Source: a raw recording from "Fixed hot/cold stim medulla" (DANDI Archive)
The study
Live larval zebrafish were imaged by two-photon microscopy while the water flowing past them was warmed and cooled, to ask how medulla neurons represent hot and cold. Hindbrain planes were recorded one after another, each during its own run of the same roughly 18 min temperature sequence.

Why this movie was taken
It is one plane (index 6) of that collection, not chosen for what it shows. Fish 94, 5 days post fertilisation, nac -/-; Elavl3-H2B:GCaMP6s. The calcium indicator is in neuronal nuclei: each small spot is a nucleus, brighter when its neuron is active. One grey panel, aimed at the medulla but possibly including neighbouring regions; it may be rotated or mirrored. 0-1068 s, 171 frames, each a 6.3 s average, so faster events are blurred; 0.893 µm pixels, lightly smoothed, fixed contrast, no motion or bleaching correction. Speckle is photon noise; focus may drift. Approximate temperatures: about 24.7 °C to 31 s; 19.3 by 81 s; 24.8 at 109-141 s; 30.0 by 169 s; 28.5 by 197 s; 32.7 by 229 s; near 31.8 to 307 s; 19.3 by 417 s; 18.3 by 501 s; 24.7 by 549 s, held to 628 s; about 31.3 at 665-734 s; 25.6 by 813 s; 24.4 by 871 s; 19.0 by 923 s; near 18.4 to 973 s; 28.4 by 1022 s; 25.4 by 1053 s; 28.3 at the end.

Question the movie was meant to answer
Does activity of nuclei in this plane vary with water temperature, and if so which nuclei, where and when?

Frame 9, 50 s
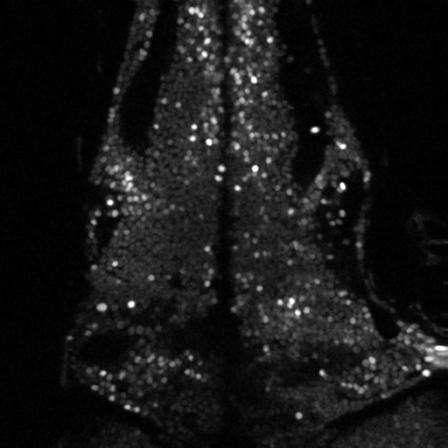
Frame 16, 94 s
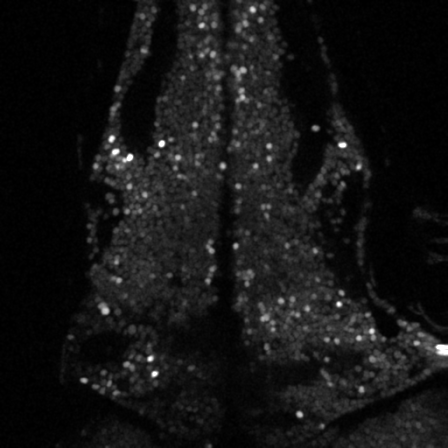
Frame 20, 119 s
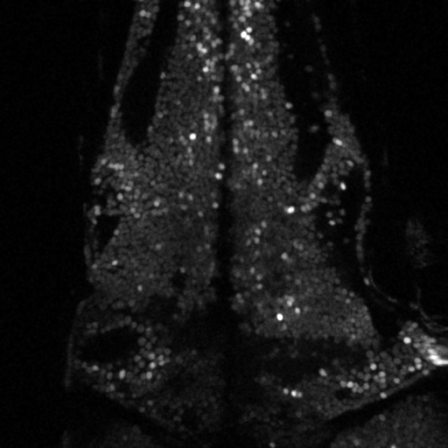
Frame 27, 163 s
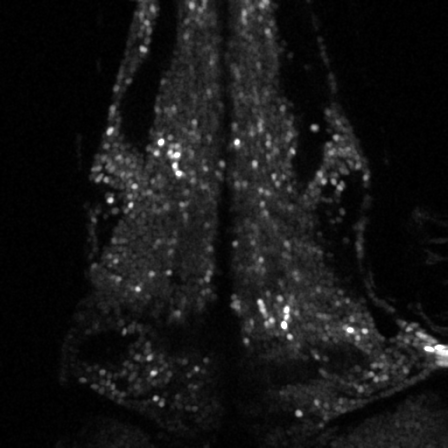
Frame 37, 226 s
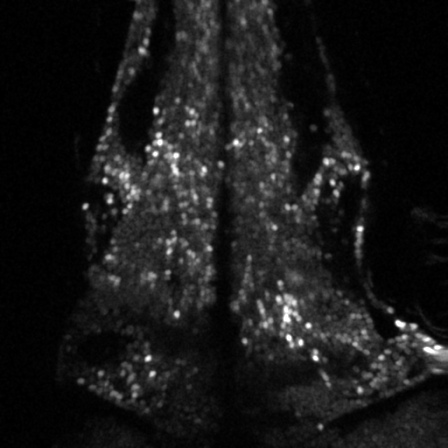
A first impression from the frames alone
Column recruitment by cooling seems to depend on where the cooling started. Seen: the columns brighten early and on both sides in the first cooling (50-57 s) and third cooling (905-911 s), but stay sparse through the second (396-427 s) and fill in only partly by 452-484 s. Calculated from the background: the average rates are nearly equal (about 0.11, 0.11 and 0.10 °C/s) and the end points are close to 19 °C. The main difference is the start, about 24.5 °C for the first and third but about 31.8 °C for the second. Neither current temperature nor average rate alone predicts this. Inference: these neurons may compare temperature with a slowly updated set point, or preceding heat may suppress them. The notes report weaker columns in the second cooling but not that the rates match. Depth at 396-427 s could still differ.

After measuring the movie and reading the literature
Weak second cooling response is confounded by focus shift
Midline hindbrain cells of a fish larva looked much less responsive when the water was cooled from a hot start, but few of the same cells were in focus then; cells that can be matched in this fish show a smaller drop at best, and in a second fish they respond more.

What could not be tested comes first. No stack, repeat run or deeper plane shows how the tissue imaged in the second cooling behaves in the other two. The cause of the missing brightness is therefore inferred.

The first reader saw that cooling to about 19 °C lights two midline columns in the first and third coolings but not in the second, which starts near 32 °C, and proposed a slowly updated set point or suppression by heat. The picture is right: 72, 48 and 82 bright nuclei, with equal logged rates.

But the cells differ. Of 146 nuclei in the third cooling, 142 are found again in the first and only 11 in the second; the dim cell mosaic agrees. Single-plane imaging without motion correction can thus produce such a gap. Averaging to 6.3 s and display clipping (0.05% of pixels saturated) would not. That temperature moved the focus is plausible but unmeasured.

Among matched active nuclei in this plane, 5 of 11 are dimmer in the second cooling than in the third, and 26 of 52 with looser matching: no consistent drop. Against the first cooling it is 29 of 45 with looser matching, a probable drop. Without dividing by the brightness of dim cells, all these comparisons are lower.

Several results speak against depth as the whole story. During the cold hold the anatomy partly returns, yet bright counts do not rise in step. In plane 5 of the same fish 51 of 83 matched nuclei are dimmer than in the third cooling, about 18% on average; plane 4 agrees only under strict matching. Equally poor matching between coolings 1 and 3 in plane 4 gave no deficit, so defocus alone does not obviously create one. Cold adaptation could contribute to the hold results.

Against a general rule, fish 92 under the same sequence has brighter matched nuclei in the second cooling: only 18 of 56 are dimmer, and its columns are visibly full. Its later cold hold is slightly lower (62 of 106 dimmer), as in fish 94. In fish 89 the whole-field mean is largest in the second cooling, without cell matching. Fish, age and depth differ, so these do not exclude an effect in fish 94.

The nearest paper opened, on mouse lamina I neurons, found cooling responses set by end temperature, not start (PMC8374708); axial artefacts are well described (PMC7318612). No source paper was found.

Verdict: the large visible gap is mostly not a like-for-like comparison. A smaller heat-history effect in one fish stays open; a set point is untested.

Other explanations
1. Preceding heat reduces the response (set point or after-suppression). About 0.3 as a modest effect in fish 94; about 0.1 as the whole gap. For: plane 5, 51 of 83 matched nuclei dimmer than in cooling 3 (log2 -0.28, -0.46 to -0.09) and 45 of 67 dimmer than in cooling 1 (-0.39); plane 4, 23 of 33 (-0.54), but 42 of 79 with an interval spanning zero at r>=0.7; holds lower in all three planes. Against: fish 92, same protocol, only 18 of 56 dimmer than in cooling 3 (+0.25, 0.06 to 0.43) and 22 of 63 dimmer than in cooling 1 (+0.23) (weaker at strictest matching). But the hold after cooling 2 is lower in fish 92 as well: 62 of 106, -0.14. 2. Residual defocus in matched nuclei. Plane 4 is a partial control against it: cooling 1 against 3 has equally poor matching (38 of 146) yet no deficit (30 of 52, log2 -0.01). 3. Adaptation to cold: could explain lower late holds, since part of those windows is later after ramp end; not the cooling-phase gap. 4. Fading or habituation: unlikely, cooling 3 is full. 5. Slower second ramp: not in the log.

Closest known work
PMC8374708 (opened by keyword) is nearest: mouse lamina I projection neurons, cooling ramps with start and end temperature varied separately; cooling responses followed end temperature, were invariant to start temperature and adapted to steady cold. Same question, different animal, region and ramp speed; its answer goes against the set-point idea but does not test fish. PMC7318612 (opened by keyword): axial shifts of several microns distort single-plane two-photon signals. Same kind of artefact; there linked to locomotion. PMC10641456 (opened by keyword): fly larva thermosensory neurons; passages read do not test start temperature. What would be left as new is a heat-history effect in fish medulla, not established here.

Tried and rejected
Full depth axis from planes 4-6: rejected, plane 6 against plane 4 correlates only about 0.1. Counts in plane 15 and fish 89: insensitive because of blur or field brightness. Ventricle area: weak depth proxy. Varying the match threshold: plane 5 deficit stays, plane 4 is unstable, plane 6 has 6 or fewer matched active cells at r>=0.85. My first reading, that depth alone explains the gap, was cut back after checks. Between my own matched tests, cooling 1 against cooling 3 also differs slightly (100 of 157 dimmer, -0.11, plane 6), so small differences of 0.1-0.2 log2 should not be over-read.

